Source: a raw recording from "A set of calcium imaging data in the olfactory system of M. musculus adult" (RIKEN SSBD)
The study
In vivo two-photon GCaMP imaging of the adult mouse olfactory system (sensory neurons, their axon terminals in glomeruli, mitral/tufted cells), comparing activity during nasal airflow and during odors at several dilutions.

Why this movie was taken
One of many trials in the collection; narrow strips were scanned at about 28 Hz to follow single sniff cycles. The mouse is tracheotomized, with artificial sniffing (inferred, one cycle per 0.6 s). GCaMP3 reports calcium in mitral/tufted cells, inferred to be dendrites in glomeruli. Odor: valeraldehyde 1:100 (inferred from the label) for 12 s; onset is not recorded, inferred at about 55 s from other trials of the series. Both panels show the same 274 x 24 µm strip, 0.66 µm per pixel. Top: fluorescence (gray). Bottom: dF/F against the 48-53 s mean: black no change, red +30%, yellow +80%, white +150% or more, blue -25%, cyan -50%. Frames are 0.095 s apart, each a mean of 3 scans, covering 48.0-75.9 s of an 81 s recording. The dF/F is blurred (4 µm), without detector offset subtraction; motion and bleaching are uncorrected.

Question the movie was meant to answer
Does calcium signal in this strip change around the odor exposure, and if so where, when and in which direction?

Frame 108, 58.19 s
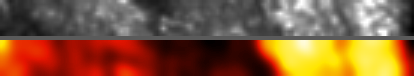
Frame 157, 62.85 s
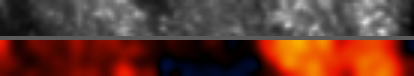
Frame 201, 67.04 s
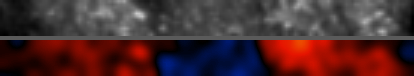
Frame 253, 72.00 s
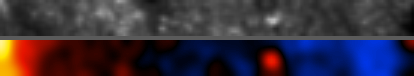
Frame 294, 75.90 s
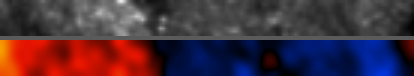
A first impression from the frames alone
The first glomerulus recruited fades during odor, then rebounds sniff by sniff once odor ends. Seen: the dim end responds first (54.95 s, about +60%) and reaches about +140% at its edge. It fades to about +5-15% by 67.04 s while the patch and far end are still driven. From about 67.4 s it climbs again over several sniffs, is about +85% by 68.66 s and swings up to about +100%, with the same spatial outline as its odor response. Raw fluorescence brightens as well. Known: inverted responses after odor occur in mouse mitral/tufted dendrites (PMC13066794), and sustained depolarization can silence sensory neurons, shown mainly without olfactory marker protein (PMC7198493). Inference: earliest onset, early collapse and a rebound during odor clearance together suit sensory neurons overdriven at 1:100, firing again as odor falls through their working range. Release from lateral inhibition is the main rival. Adaptation alone predicts no second response near the size of the first. The notes say the after-response repeats in three other trials.

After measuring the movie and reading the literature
Glomerulus fades in odor, fires after odor ends
In all four recordings of one spot in one mouse's smell-processing center, a single unit responded at once to a strong odor, went almost silent while the odor was still on, and lit up again sniff by sniff for several seconds after it stopped; why is not known.

What this dataset cannot test comes first: there is no second dilution, no sensory-terminal movie, no odor trace and no blank. The event is firm; its cause is open.

Each glomerulus gathers input from one receptor type, and the indicator is inferred to lie in the dendrites of the output cells. The claim is that one glomerulus, cut by the dim edge of the strip, switches off in odor and on again afterwards. It does, in 4 of 4 trials of this one glomerulus. Fluorescence peaks within about a second, decays with a time constant of 1.7-2.1 s, and is at +8 to +12% by 65-67 s while the patch is still driven. The far end is still driven in 3 of 4 trials. From 67.3-67.6 s the edge climbs over several sniffs to sniff peaks of +100 to +112%. Onset and rebound share a map (r = 0.90-0.96). Registration keeps the rebound in 4 of 4, and three-pixel shifts fall at least 2.3-fold short. Averaging, blur and clipping cannot create it. Two parts of the original reading are weaker: its lead over the far end is under one frame, and the left glomerulus also gains slightly after odor.

Why does it return? Before odor, the edge's sniff modulation is not distinguishable from zero in 4 of 4; in the rebound it is 11-19 times larger. I infer that inhaled odor below the other glomeruli's threshold drives it, and that this glomerulus answers best at intermediate concentration, as many output glomeruli do (PMC11908152). I put this at 45%. Three measurements count against it. The other driven glomeruli switch off with a time constant of 0.34-0.47 s, showing no lingering odor. The rebound is still near maximum 7-8 s later in two trials. And its peak moves earlier in trial order, 75.6 to 71.9 s. Release from inhibition, or after-activity without odor, is nearly as likely (35%): the return begins 0.2-0.3 s after the patch's half-fall. One trial, in which a neighbor collapsed mid-odor without relieving the edge, speaks only weakly against it.

Overdriven sensory neurons, the first reader's mechanism, remain possible (20%, within the 45%). Firing of such neurons is brief at strong stimulation, but terminal signals are mostly reported as tonic and monotonic, and silencing was shown mainly without olfactory marker protein.

The nearest paper opened, PMC13066794, already reports seconds-long OFF excitation in mouse output glomeruli suppressed by odor. What is left as new is onset, fade and sniff-locked return in a single glomerulus. The source paper could not be read, so it may show this. A well-replicated new case of a known kind, in one animal.

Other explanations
Sensory-neuron overdrive (first reader's mechanism), a part of the 45%: about 20%. For: receptor neurons fire only briefly at strong stimulation (review PMC8369031). Against: that review reports mostly monotonic, tonic terminal signals, with one exception; silencing was shown chiefly in OMP-null neurons while controls kept firing (PMC7198493). No terminals imaged here.

Release from inhibition or post-inhibitory/persistent after-activity without remaining odor: about 35%. For: rebound starts 0.2-0.3 s after the patch's half-fall in 4 of 4; driven glomeruli switch off fast; OFF excitation lasting seconds is published (PMC13066794); excitability after odor may differ from baseline, so absent baseline modulation does not exclude it. Against: sniff drive not detectable before odor; in 1 of 1 trial where a neighbor collapsed mid-odor (1_2, far end 0.48 to 0.24 by 64 s) the edge kept declining. The patch stayed active and off-strip glomeruli are unseen, so this is weak.

Delivery artefact (valve, late contaminant, a changed line): about 15%. For: rebound timing shifts with trial order; no blank trial. Against: the patch stays driven through odor in 4 of 4 and no region in the strip other than edge and left gains after odor; growth is gradual.

Drift, focus or bleaching: under 5%. Registered data keep the rebound in 4 of 4; ±3 px shifts reach 0.081 at most, 2.3-2.6 times too small. No calcium-independent reference.

Adaptation alone: predicts no second response of 0.67-0.76 of onset; rejected, but adaptation combined with remaining odor is not.

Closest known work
Nearest: PMC13066794 (opened in parts): mouse mitral/tufted glomeruli and locust projection neurons show OFF responses anticorrelated with ON responses, lasting seconds, including rebound excitation of glomeruli suppressed during odor. Same: dendritic glomerular OFF excitation, driven glomeruli suppressed afterwards. Left as new: the same glomerulus is first strongly excited, fades without going below baseline, then is re-excited in the same map, resolved by sniff (one glomerulus, 4 of 4 trials). That paper left concentration untested.

PMC11908152 (opened in parts): increase-then-decrease concentration responses in mitral/tufted glomeruli, linked to sensitivity and inhibition. Differs: separate concentrations; no offset response found in the passages read.

PMC8369031 (opened in parts): review of receptor-neuron transients at high concentration; cites Lecoq 2009 as the exception at terminals (PMC6666444 not open).

PMC7198493 (opened in parts): depolarization silencing in OMP-null receptor neurons, not wild-type bulb output.

PMC6397952 (opened in parts): mitral/tufted units selective for concentration increments or decrements; no onset-fade-return in one unit in the passages read.

PMC3578271 (opened in parts): juxtaglomerular OFF cells, distinct from ON cells in the example shown.

PMC8059884 (opened in parts): glutamate input adapts or is suppressed over sniffs, and mitral/tufted suppression mostly mirrors input; no offset rebound in the passages read.

PMC7335155 and PMC4585128 (opened, no match for offset terms).

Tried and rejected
Image motion: registered all four movies and re-measured, and predicted the edge signal from ±3 px shifts; neither removes or makes the rebound. Display saturation, baseline clipping, duplicated frames: negligible. Copies of one trial: the four movies differ. Whole-strip brightening: mid, patch and far end fall below baseline in 4 of 4. Averaging: the grayscale used is not baseline-divided, and a 3-scan mean cannot make a change lasting seconds. Smoothing: the rebound persists in x 4-14 px, away from the frame border. Excerpt: the first 48 s and last 5 s are unseen, so earlier spontaneous events and the end of the rebound are unknown. Clear first recruitment: lead under one frame. Slow odor clearance visible in other glomeruli: looked for, not found (tau 0.34-0.47 s). A check stopped on an argument error and was rerun as a check.

